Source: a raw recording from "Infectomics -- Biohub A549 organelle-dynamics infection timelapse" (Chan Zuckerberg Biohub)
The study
Live A549 human lung adenocarcinoma cells carrying fluorescent reporters are filmed in 3D on Mantis, a microscope combining label-free and light-sheet fluorescence imaging. One well is uninfected; others received dengue or Zika virus at MOI 5. Each condition has 81 fields.

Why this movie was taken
It is one field of the uninfected control well B2 (no virus or vehicle added), for comparison with the infected wells. It was not chosen for what it shows and may be uneventful. Left: fluorescence, green = CAAX-mScarlet (plasma membrane), magenta = H2B-IFP (nucleus). Right: label-free phase of the same field, one plane. No channel reports infection. There are 11 frames, 120 min apart, from 5 h to 25 h after the other wells were infected (taking the archive's 'hours post perturbation' as the first frame); 0.260 µm per pixel. Fluorescence is a projection that may not span the cells' whole depth, shown at fixed contrast with gamma 0.7; the brightest parts can saturate. Bleaching, drift and focus are not corrected. Events shorter than 2 h can be missed, and fields of one well may overlap.

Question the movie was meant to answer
How do the shape, position, number, membrane and nuclei of uninfected cells behave over these 20 h, as a baseline for the infected wells?

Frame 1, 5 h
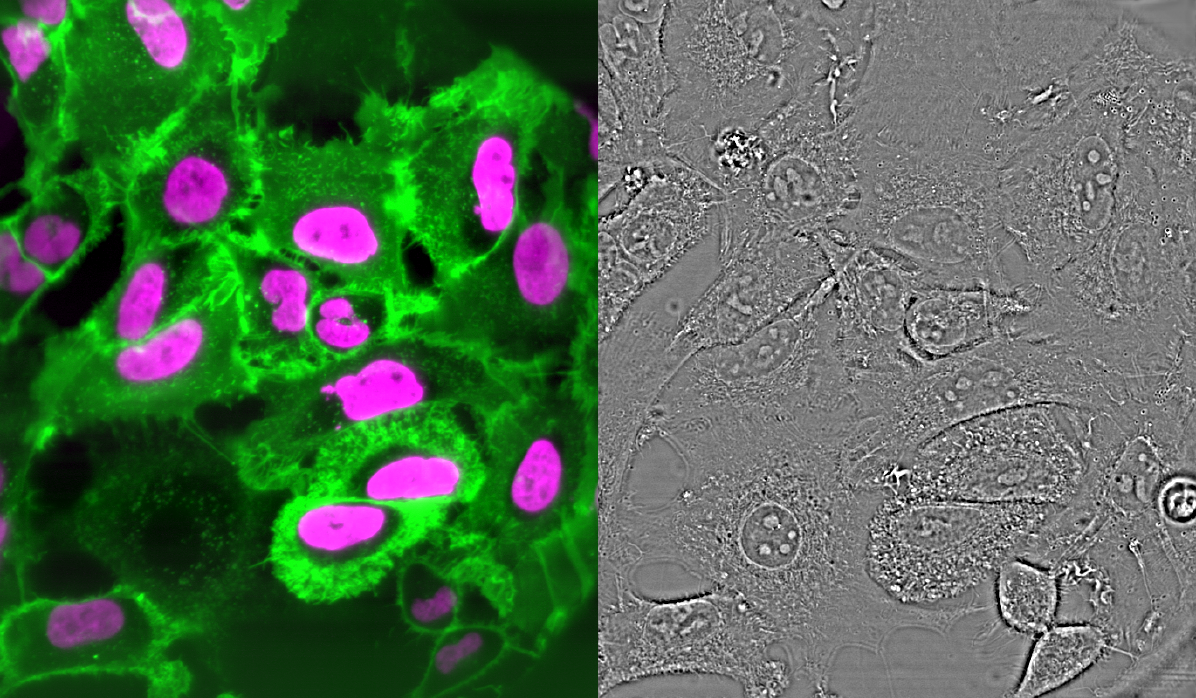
These uninfected A549 cells form an adherent, nearly continuous epithelial layer, the baseline against which dengue- and Zika-driven rounding, death or nuclear change would be judged. CAAX-mScarlet carries a lipid anchor that holds it in the plasma membrane, so it outlines borders, protrusions and, as puncta, probably endosomes. H2B-IFP sits in nucleosomes and reports chromatin. A549 cells normally crawl, exchange contacts and divide about once a day.

Most cells are now well spread and in interphase: chromatin fills smooth oval nuclei with nucleoli excluded as dark holes, and I see no clear mitotic figure. Membrane is concentrated in fine, spiky projections where neighbours meet, while gaps leave room for movement. Two bright cells pressed along a straight border, with parallel nuclei and granular surfaces, may be recent sisters, though their division was not filmed.

The population is already heterogeneous without virus. One nucleus is blebbed with small chromatin fragments beside it, and a compact cell has a deeply cleft nucleus, probably reflecting the genome instability of this cancer line. Two small, angular, refractile cells with dim H2B look poorly spread or stressed. One large cell has a clear nucleus in phase but almost no reporter, so counting by H2B alone would miss it.

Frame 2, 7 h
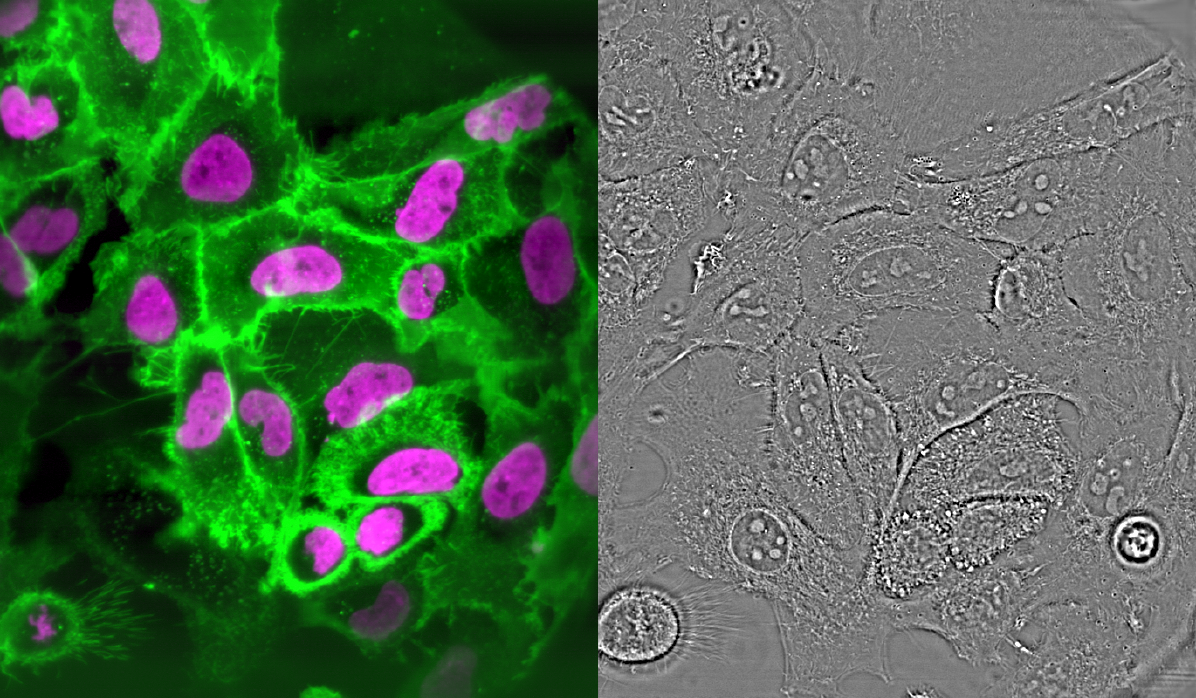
The layer is proliferating as well as rearranging. The lower of the two bright, granular cells has very probably divided: where it had one large nucleus, two smaller ones now lie in compact, similarly granular cells separated by membrane, while its upper neighbour keeps its single nucleus. A whole mitosis typically fits within 2 h, so it fell between frames. A cell dividing now is unlikely to have been newborn at 5 h, which weakens my "recent sisters" reading.

The spread cell in the lower-left corner has probably entered mitosis: a rounded cell now sits there with condensed, irregular chromatin. Radiating retraction fibres hold its former footprint and would guide respreading.

The two angular, refractile cells have apparently flattened, with dim nuclei now in spread cells nearby, so they were probably respreading rather than dying. Central cells exchanged neighbours; the compact cell with the cleft nucleus probably moved away from its partner. The blebbed nucleus persists in interphase.

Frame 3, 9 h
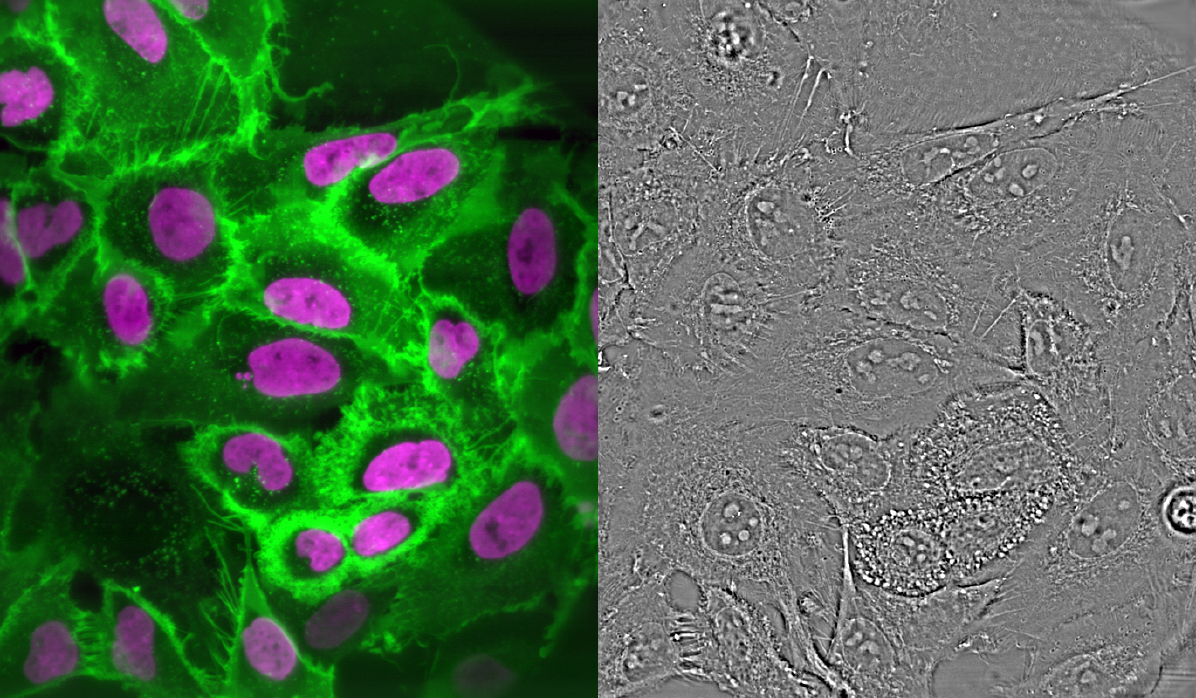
The lower-left mitosis has very probably finished. Where one rounded cell held condensed chromatin, two cells now lie side by side with smooth, decondensed interphase nuclei and are joined by a comb of membrane spikes. Exit from mitosis, cytokinesis and respreading therefore all fit within 2 h, with re-adhesion probably guided by the retraction fibres.

Migration is remodelling the rest of the layer. The upper-right elongated cell has pulled its nucleus inward beside a neighbour and trails a long, thin tail, as crawling cells do when their rear detaches slowly. The central pair has separated: the cell with the kidney-shaped nucleus remains, while its partner probably crawled toward the lower edge, where a tailed cell has appeared. The cell with the blebbed nucleus moved into the vacated space, its fragments still beside the nucleus like micronuclei.

The granular daughters remain side by side with their nuclei apart. A CAAX-rich band, several times brighter than the membrane over either nucleus, still runs between them, but phase no longer shows a sharp border there, so cytokinesis may not be complete.

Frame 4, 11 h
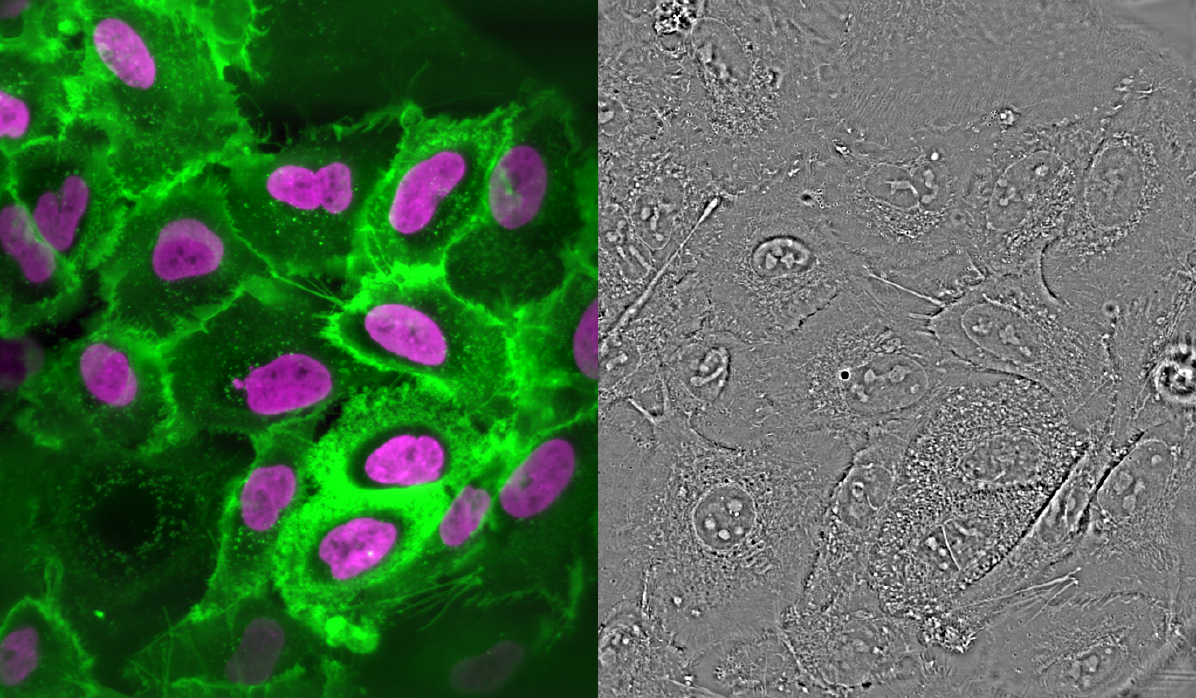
The lower granular cell has very probably become binucleate. The separate nuclei of its two daughters are replaced by one oval chromatin mass in a single perinuclear zone, with no CAAX band across it, and phase draws a sharp line through the mass, as two abutting nuclear envelopes would. Relative to the undivided upper granular neighbour, its H2B content matches both daughters together (about 0.9, against 0.8 to 0.85 for their sum at 7 and 9 h). A departed daughter would have roughly halved it, so the cleavage furrow probably regressed. Overlapping daughters remain a weaker alternative.

The layer stays migratory, with no clear mitotic figure. The cell that trailed a long tail along the upper edge of the bright cells has probably released it and contracted, and its already lobed nucleus is now deeply constricted at its middle. In the centre, the cell above the blebbed nucleus has crawled about 27 µm, probably into the place the compact cleft-nucleus cell held, and is now bright and spiky-edged. The slender cell wedged beside the granular pair is probably that cleft-nucleus cell, some 44 µm away. The kidney-shaped nucleus has stayed beside the granular pair, and the blebbed nucleus keeps its attached fragments.

Of the lower-left daughters, only one is still identifiable; the other may have moved away.

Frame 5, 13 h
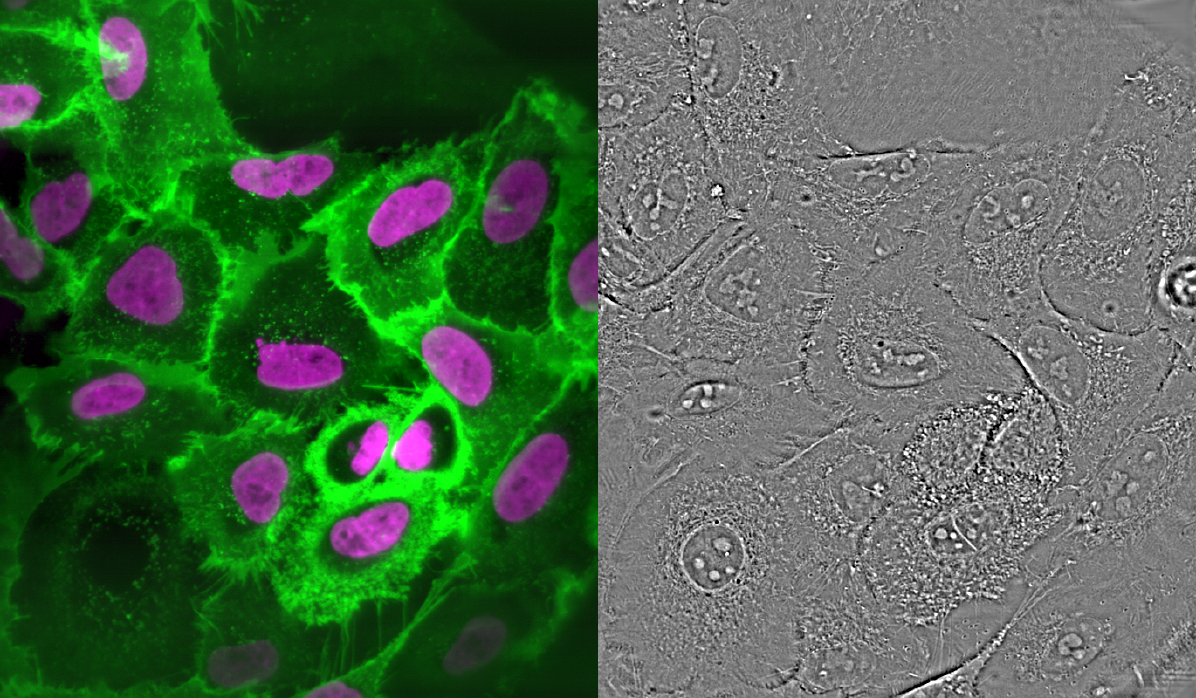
The upper granular cell has very probably just divided. Its single large nucleus is replaced by two smaller, H2B-bright nuclei, each in its own compact compartment, with a CAAX-rich membrane between them that phase also shows as a sharp border. Their compact, bright chromatin and position close to the new border suggest late telophase or early G1, before decondensation and respreading are complete. A faint chromatin fragment beside one daughter nucleus may be a missegregated chromosome forming a micronucleus, which is common in cancer lines.

The lower granular cell keeps its combined chromatin mass in one membrane-free zone, with the same sharp line across it in phase and nucleoli on both sides. This fits two abutting nuclei left by the division seen at 7 h, although a deep envelope fold could draw a similar line.

Migration continues. The slender wedged cell is gone from its place, and probably crawled to the lower edge, where an elongated, tailed cell now lies. The cell with the blebbed nucleus has spread upward, keeping its fragments. The constricted nucleus at the upper edge of the bright cells remains two-lobed, so it is not a passing deformation.

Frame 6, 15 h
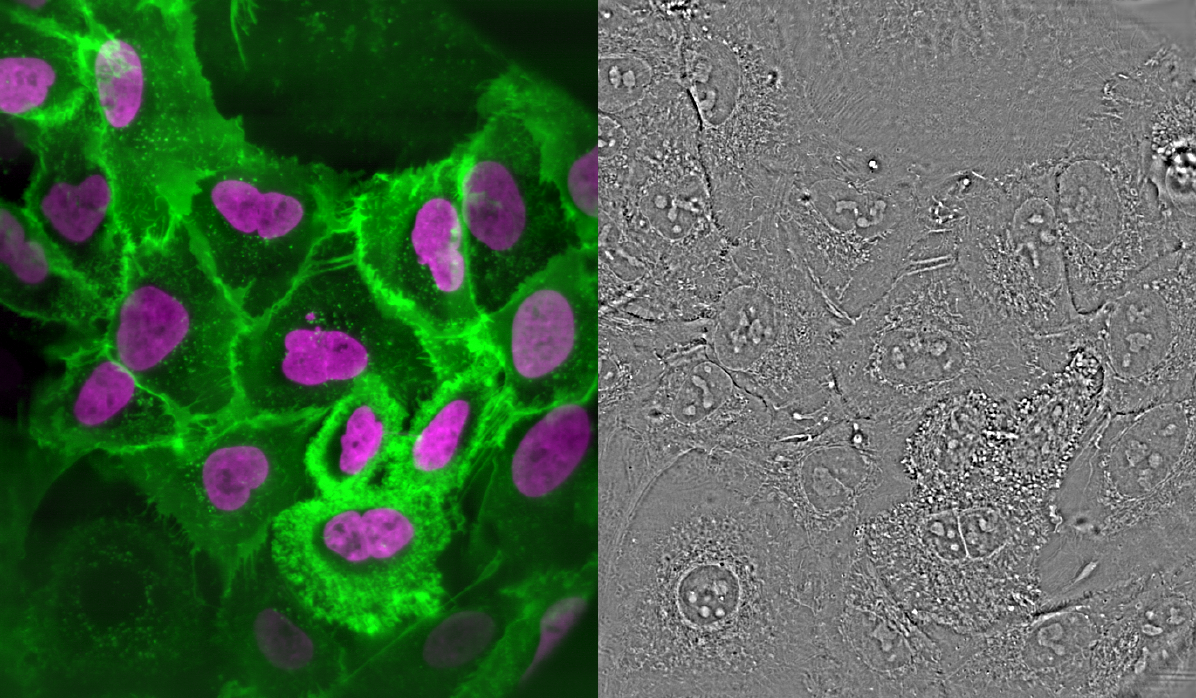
The two daughters of the upper granular cell have moved into G1, but a chromatin bridge ties them together. Their nuclei have enlarged and lost the compact, bright look of telophase, H2B now shows texture and nucleolar holes, and a gap is opening between the cells as one stretches away along spiky, CAAX-rich contacts. A continuous thin H2B thread crosses between the two nuclei, several times brighter than the cytoplasm beside it, so sister chromatin probably failed to separate completely. In other human cells such bridges delay abscission, or make the furrow regress if the canal is not stabilised [PMC8699595]. The small fragment is no longer distinct, so the micronucleus remains unproven.

The lower granular cell now shows two rounded chromatin masses meeting at a sharp line, with no membrane partition around them. This strengthens the binucleate reading.

The cell with the blebbed nucleus survives, with one fragment now clearly separate from its more indented nucleus. Neighbours keep migrating: fine strands span a newly opened contact beside the two-lobed nucleus, probably retraction fibres.

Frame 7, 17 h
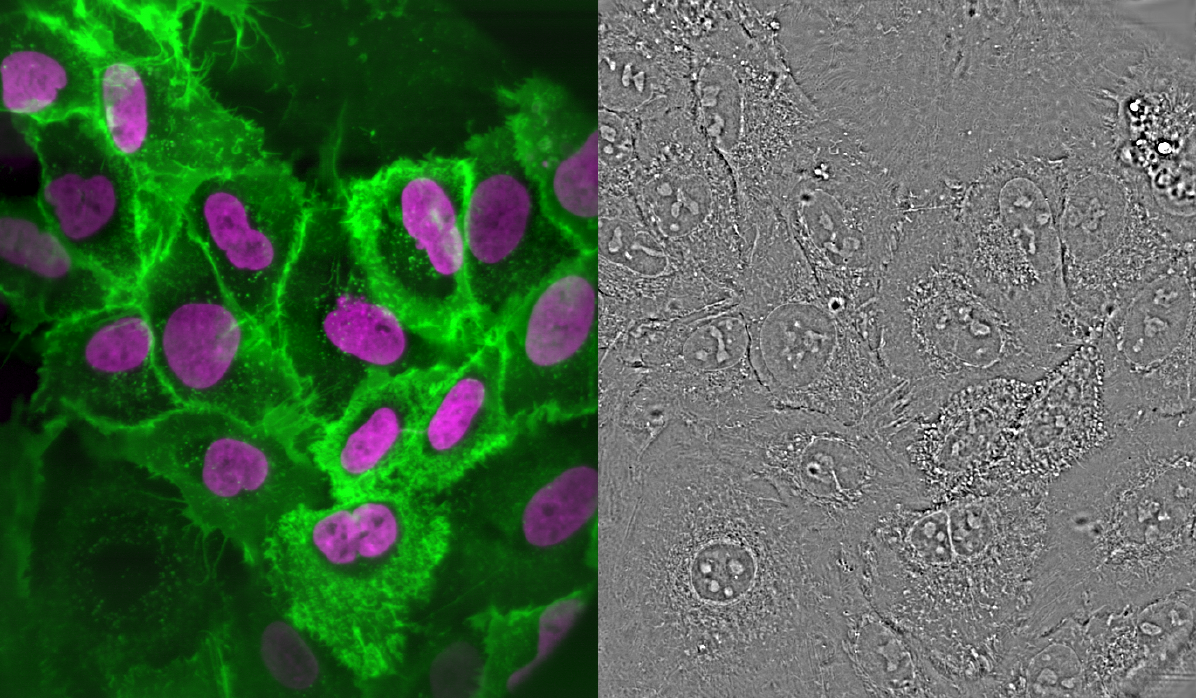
The upper granular daughters continue in G1 with their chromatin bridge intact. Their nuclei are smooth ovals, the gap between the cells has closed, and a CAAX-rich band with a border in phase still separates them, yet the H2B thread clearly crosses that division plane from nucleus to nucleus.

The lower granular cell still holds two chromatin masses divided by a sharp line, again fitting abutting nuclei. It has extended a tapered process downward.

Crawling and local rotation dominate elsewhere. The two-lobed nucleus has turned with its cell and kept its constriction; the fibres beside it are gone, and its former contact has become a cleaner border. The blebbed nucleus is more oval, its small bodies now clustered against one end, so the separate fragment may be overlapped rather than lost.

A refractile, vesicle-filled body at the upper right edge lies against an intact nucleus and contains several small, bright H2B specks. It is probably the remnant of a dead cell with fragmented chromatin, possibly being engulfed by the neighbour beneath it, so such bodies can occur without virus.

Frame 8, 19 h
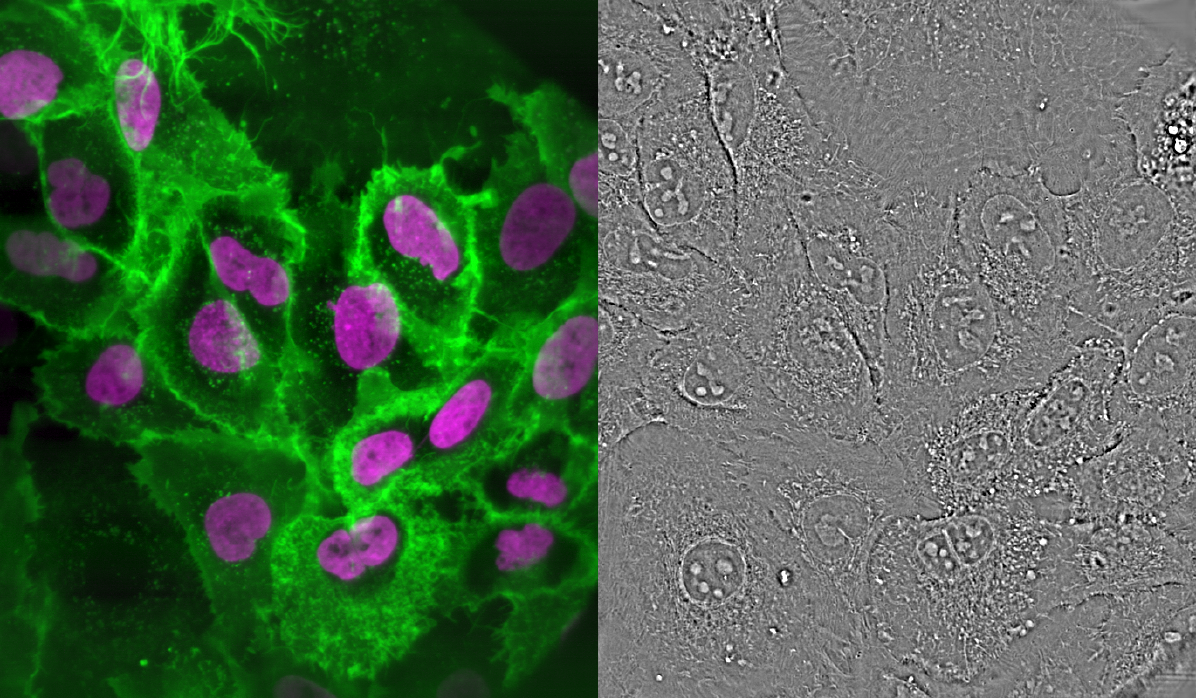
Cytokinesis of the upper granular pair has very probably failed. The CAAX-rich band that separated the two nuclei at 17 h is gone, and both now lie in one membrane-free perinuclear zone, with a thin H2B thread still linking them and the lower nucleus tapering toward it. Chromatin caught in the division plane can make the furrow regress in other cells, so the bridge is the likely cause. Both nuclei remain smooth and in interphase.

The lower-right spread cell has very probably divided. Its single large nucleus is replaced by two small, irregular ones in compact cells with CAAX-rich membrane between them. Both are clearly smaller than the original, as expected of early-G1 nuclei still expanding, so mitosis and cytokinesis probably fell within this 2 h gap.

The large oval nucleus beside the two-lobed one has turned mottled, and the coarse texture is in H2B itself rather than in membrane lying over it, so this cell is probably condensing its chromatin in prophase. The cell with the blebbed nucleus has barely moved but now presses against the cell above it, and only small protrusions remain on its nucleus.

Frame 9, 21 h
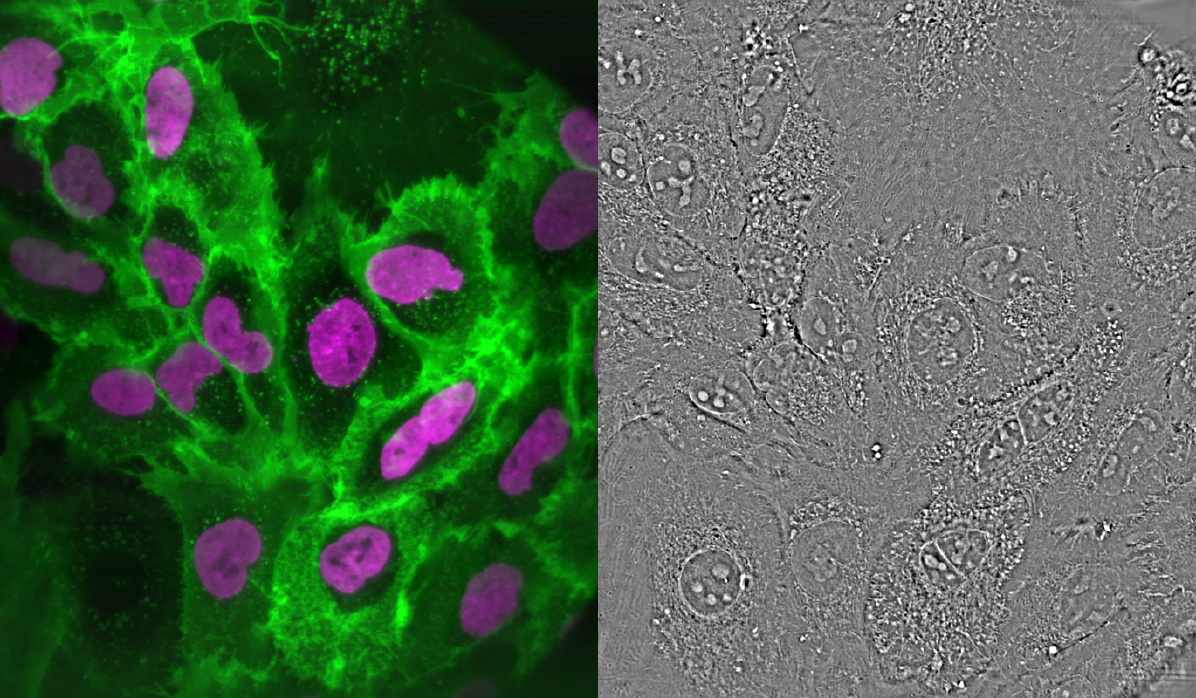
The large mottled nucleus beside the two-lobed one has very probably divided: two smaller, irregular interphase nuclei of nearly equal size (about 185 µm² each) and similar H2B content now flank the two-lobed cell, and the original is gone. This supports chromatin condensation at 19 h; that the two daughters lie on either side of a neighbour shows how quickly new cells are wedged apart.

The cell with the blebbed nucleus is probably next. Its nucleus, still carrying a tiny bud and a detached speck, has become large, oval and coarsely textured, as in early prophase. The cell above it, a different one, has spread a spiky margin toward the dim area, and its nucleus now shows a bleb of its own.

The upper granular pair now forms one binucleate cell. The two interphase nuclei have come together end to end inside a single membrane-free perinuclear zone, the thread is no longer visible between them, and the line between them in phase seems to be their touching envelopes. The lower granular cell, with its similar line between chromatin masses, may have formed the same way.

The lower-right daughters have enlarged their nuclei and moved apart, supporting that division.

